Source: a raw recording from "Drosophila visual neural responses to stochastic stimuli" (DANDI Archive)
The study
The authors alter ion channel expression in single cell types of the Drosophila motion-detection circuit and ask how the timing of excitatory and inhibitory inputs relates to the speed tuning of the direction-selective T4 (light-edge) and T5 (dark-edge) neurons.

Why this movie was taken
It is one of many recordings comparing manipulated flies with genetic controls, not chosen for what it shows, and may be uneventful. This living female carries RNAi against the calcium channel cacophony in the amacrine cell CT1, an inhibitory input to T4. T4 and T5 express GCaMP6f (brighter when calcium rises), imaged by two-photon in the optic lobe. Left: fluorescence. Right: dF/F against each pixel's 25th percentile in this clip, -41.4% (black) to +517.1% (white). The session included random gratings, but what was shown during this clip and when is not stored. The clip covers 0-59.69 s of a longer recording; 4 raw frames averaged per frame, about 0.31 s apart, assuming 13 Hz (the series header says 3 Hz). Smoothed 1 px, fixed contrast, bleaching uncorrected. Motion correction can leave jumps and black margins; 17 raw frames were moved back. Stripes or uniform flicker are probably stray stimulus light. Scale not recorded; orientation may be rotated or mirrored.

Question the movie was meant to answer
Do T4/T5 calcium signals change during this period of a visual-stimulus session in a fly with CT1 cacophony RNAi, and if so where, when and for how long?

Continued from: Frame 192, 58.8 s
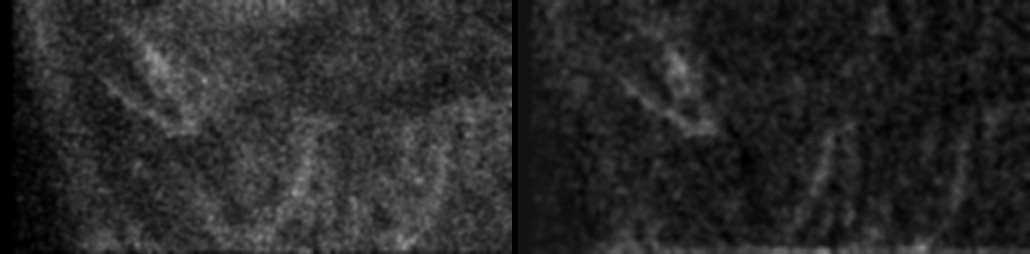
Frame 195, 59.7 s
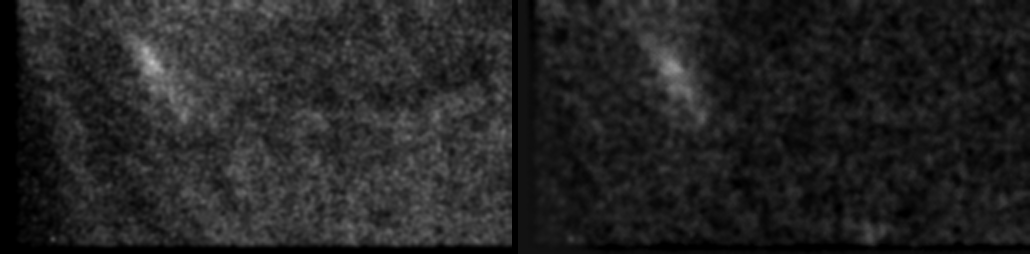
T4/T5 signal gathers into one elongated patch of neuropil as the other raised processes fade. The curved neurites below the layer weaken by 59.1 s and are nearly gone by 59.4 s. The outer arm of the bent process shortens and disappears over the same time, while its inner side sharpens and then broadens into an oblique patch that is brightest, in both raw fluorescence and dF/F, at 59.7 s.

The patch lies where the compact patch flared and spread at 11.4-11.7 s, and it again follows the bent process by about 2 s. This recurring order, about 48 s later, suggests that an edge moving as in the first response is recruiting the same columns, which are still gaining calcium. The neurites' loss over about 0.6 s suits GCaMP6f decay after a brief drive. The lower margin widens, so slight movement may change the outlines, but the recurrence makes a change of focal plane the weaker explanation.

The clip ends before the patch falls or the signal moves on, so the response's duration is unknown, and no CT1 effect can be judged.

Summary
T4 and T5 neurons compare excitation and inhibition from neighbouring points in space, and calcium rises when an edge moves in their preferred direction. CT1 inhibits both. Here the population stayed near rest until about 9 s, then gave four travelling responses. At 11.4-14.2 s signal passed from an oblique band through a cluster and rounded patch and along a strip to the field edge. At 24.3-26.2 s it followed the same path again. At 32.9-35.7 s it ran the opposite way, inward along a parallel layer just above that strip, and at 45.2-47.7 s it repeated that. Each wave took about 1.3-1.6 s over the stretch in view. The outer band joined only the first and third waves, its peak moving downward and then upward. Weaker, untravelling brightenings came near 16, 20 and 44 s. A fifth response began at 57.8 s with the opening structures of the first. Brain movement was small, mostly 1-3% of the field width, and does not account for these ordered, repeated waves.

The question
Largely answered. T4/T5 calcium changes at about 9-15, 24-26, 33-38 and 45-49 s and from 57.8 s to the end, in successive stretches of neuropil that each rise to 200-300% dF/F or more and mostly halve within 0.3-0.6 s. The 0.0 s frame shows the near-quiet state; 12.9 s lies in the first wave; 35.1 s in the third, as it leaves the layer; 59.7 s in the fifth, with no visible end. Four other flies of the data set, two with the same knockdown and two controls, also respond around these times, so the cause is very probably a shared stimulus, although its record is missing. One fly without measured stimulus speeds cannot give speed tuning or show what the CT1 knockdown does.

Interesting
1. Two adjacent layers carry waves in opposite directions. This fits lobula plate layers 1 and 2, where T4 and T5 cells preferring front-to-back and back-to-front motion end (PMC5582866), though the orientation is unknown and layers 3 and 4 are possible. Confidence is moderate. Edges of known direction would identify them.

2. The diffuse background, even outside the tissue, rises with the first and third waves and falls with the second and fourth, as stray light would if light and then dark edges crossed the screen. The two layers respond to both, the outer band to light edges only but in both directions. The outer band may therefore be T4 dendrites in medulla M10. The bent process at 9, 33 and 58 s would then be T4 neurites. Confidence is moderate for polarity, low to moderate for identity. Separate T4 and T5 driver lines would test it.

3. An arched process and the outer band's upper end rise together near 16, 20 and 44 s, with no wave. This may be a small change of depth, or a change in the fly's state: in other work, locomotion and octopamine raise the responses of fly motion-vision neurons (PMC3810598). Confidence in a state effect is low. Recording leg movement and a calcium-insensitive red marker would separate these.

